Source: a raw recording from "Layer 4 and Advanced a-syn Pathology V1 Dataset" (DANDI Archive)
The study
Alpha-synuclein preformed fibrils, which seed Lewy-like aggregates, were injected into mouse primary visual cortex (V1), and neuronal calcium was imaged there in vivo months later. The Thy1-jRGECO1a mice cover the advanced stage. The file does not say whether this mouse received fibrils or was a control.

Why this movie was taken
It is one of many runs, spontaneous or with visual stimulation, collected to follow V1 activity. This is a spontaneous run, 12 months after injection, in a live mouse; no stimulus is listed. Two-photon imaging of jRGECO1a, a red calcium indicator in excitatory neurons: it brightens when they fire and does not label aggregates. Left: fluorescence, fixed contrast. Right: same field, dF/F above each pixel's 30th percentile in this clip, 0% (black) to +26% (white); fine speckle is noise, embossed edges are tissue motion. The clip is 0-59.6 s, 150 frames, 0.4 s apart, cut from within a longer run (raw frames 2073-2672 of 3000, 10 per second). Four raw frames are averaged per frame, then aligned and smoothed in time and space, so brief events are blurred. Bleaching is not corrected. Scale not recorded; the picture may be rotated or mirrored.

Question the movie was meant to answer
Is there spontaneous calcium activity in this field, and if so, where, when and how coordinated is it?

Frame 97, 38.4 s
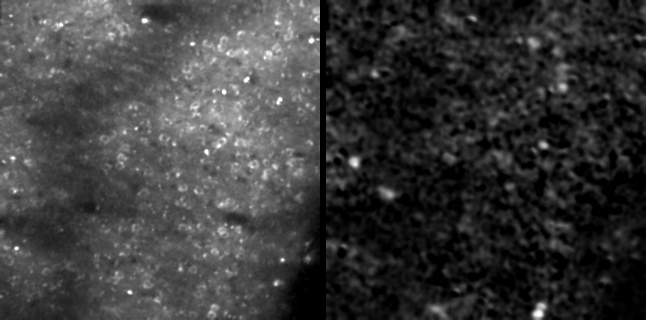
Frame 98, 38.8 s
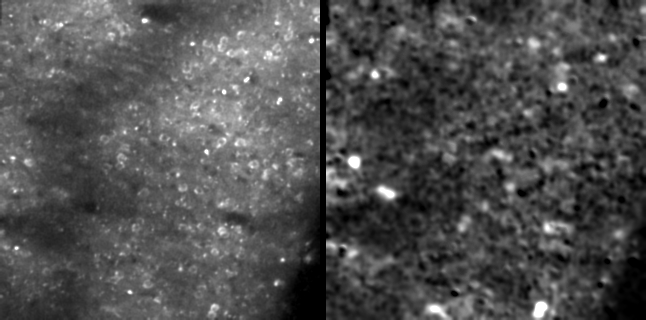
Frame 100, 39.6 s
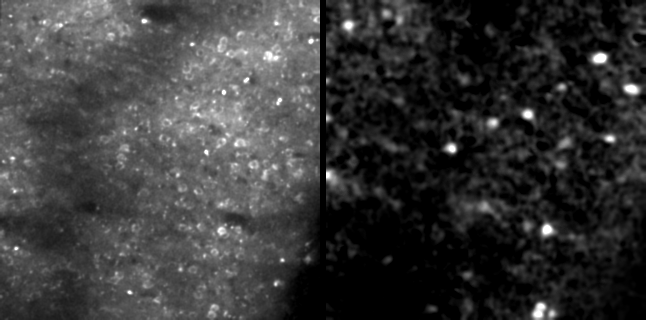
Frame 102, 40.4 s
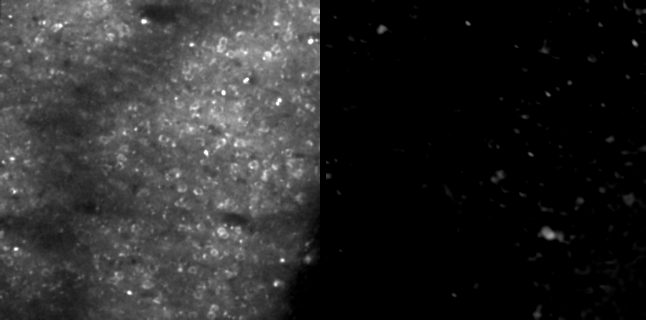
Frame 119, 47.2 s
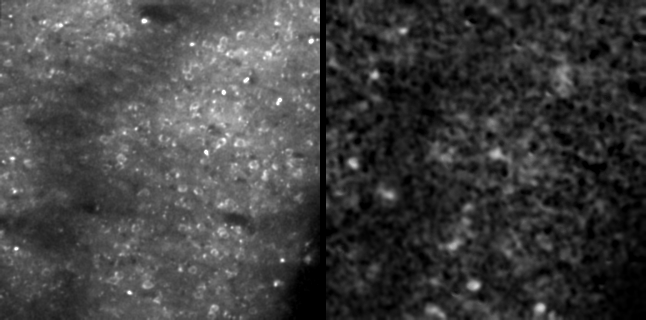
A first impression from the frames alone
An ensemble fires twice in the same order, 8.8 s apart. Frames and the earlier counts: the 38.4-39.6 s bout recurs at 47.2-48.4 s. 20 of 22 sites are shared, all ten leaders lead again and eight of ten followers follow again. Known: spontaneous ensembles recur in mouse V1. Inference: the order lasts about 1 s, much longer than monosynaptic delays, so recruitment passes through recurrent steps or follows a slowly changing state input. The background predicts activity, not an ordered repeat.

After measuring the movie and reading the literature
Two cell groups fire in order, twice
In a live mouse's visual cortex, a burst in which one set of nerve cells lit up and another followed about half a second later recurred once, 8.8 seconds on; of the cells that fired again (about half), most kept their early or late place.

Most of this minute of V1 activity is sparse and uncoordinated. Two population bouts, near 39 s and 48 s, are the only ones above a circular-shift null. The signals come from cells: ring-shaped somata fill in and a dendrite-like process lights up, while the image moves about half a pixel at most.

Of 32 sites picked in the first bout, 19 fired in the second: 11 of 13 leaders, 8 of 19 followers. Of those 19, 16 kept their early or late place; in the reverse direction 17 of 17 did. Timing across bouts correlates at 0.59-0.86, shuffled p below 0.01. Over 11,369 window pairs, every repeat of 8 or more sites lies in these two bouts. The observation holds.

It needs trimming. The order is two steps, 0.45-0.6 s apart; inside either group nothing repeats, and a looser detector gives only 0.53. The groups are intermingled. Follower membership recurs only about half the time. A template test that first looked supportive proved unspecific in other movies and is withdrawn.

Could processing produce it? Averaging four raw frames and symmetric 1-2-1 smoothing blur timing, and the lag is only about one frame, so finer order is invisible; but a symmetric filter adds no lag to one group of cells. Amplitude and position do not explain it. The 60 s excerpt, from a 300 s run, limits the count to two.

The cause is untested: no behaviour or screen record exists here. Each bout rides on a field-wide brightening and dip, and displacement peaks after the leaders start, which suggests an arousal or movement episode; yet five of eight fast shifts recruit neither group, and the shift reverses sign between bouts. A third event fired several leaders and almost no followers, so partial leader activation did not recruit followers. A sensory event also remains possible: gratings in the same mouse make bursts refire up to 24 of 30 sites, once with fair order, though the 4 s grating rhythm is absent here.

None of four other movies matches; the same mouse's other spontaneous run has only weak, small repeats, in another field. Fibril status is unknown. Recurring sequences of about 1 s in spontaneous mouse visual cortex are already reported in PMC8376248, and arousal-linked cascades in PMC12021030. This is a clean small case of a known kind. The deciding test is the full 3,000-frame run at 10 Hz with behaviour and screen records.

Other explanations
1. Light, sound or screen event with onset and offset responders: about 23%. For: in the same mouse's grating run, bursts refire up to 24 of 30 sites, one pair with rho 0.62-0.65, so stimulus-locked repeats can look similar. Against: this run lacks the grating run's 4 s rhythm (its autocorrelation peaks 0.63-0.71 at multiples of 4 s; here only the 8.4-8.8 s bout interval, 0.38). Light leak cannot be judged: the dark corner is clipped to zero.

2. Local recruitment of followers by leaders through recurrent steps (first reader's first option): about 20%. For: fixed two-step order, intermingled groups. Against: no graded order inside the groups, and a third leader event with 1 of 19 or 2 of 11 followers. Not excluded, since fewer leaders fired then.

3. Motion or focus artefact: under 4%. For: image-to-reference correlation is lowest in the bouts. Against: shifts at most 0.56 px, opposite in sign, while whole somata gain 10-40%; activity itself lowers that correlation.

4. Chance, or baseline, averaging or smoothing: about 2%. Against: cross-defined permutations and the exhaustive scan. Half-widths of leaders and followers are alike in bout 1 (2.5 and 2.6 frames) but followers are broader in bout 2 (3.2 against 2.5), so part of a follower's late peak could be slower dynamics; the later half-rise argues against that being all.

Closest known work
NEAREST: PMC8376248 (opened), Long-term stability of cortical ensembles. Same: two-photon calcium imaging of spontaneous activity in awake mouse visual cortex; recurring ensembles, and recurring sequences found with seqNMF in windows of about 1 s, persisting across days. Differs: GCaMP6, no fibrils, no two-step leader/follower description. What is left as new is only the two-step form with leaders able to fire largely without followers, in one field.

PMC12021030 (opened), forebrain spiking cascades. Same: neurons including V1 fire at consistent phases of recurring arousal-linked cascades. Differs: Neuropixels, brain-wide, multi-second, slower than here.

PMC8643497 (opened), S1 two-photon imaging nine months after striatal fibrils. Same: synucleinopathy model, raised whisking-linked synchrony. Differs: S1, pairwise correlation, no order test.

PMC4697467 and PMC4815764 (not opened; openings seen): repeating spatiotemporal patterns in spontaneous cortical activity and in network bursts. Adjacent only.

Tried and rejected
Template test: not specific, other movies reach 0.85-0.90; withdrawn. Whole-frame correlation: bout diagonal 0.29-0.33 against reverse 0.19-0.25, but drift correlations early in the clip are as high; not relied on. First cross-movie bout test: its windows overlapped in 441 (rho -0.50); replaced by the non-overlapping scan of a check. Light leak in the dark corner: clipped. Finer order within groups and a travelling wave: absent. Matching the field to the same mouse's other runs: no match. Hand-picked leader and follower lists serve for display; the statistics use automatic sites. Two scripts failed and were rerun.

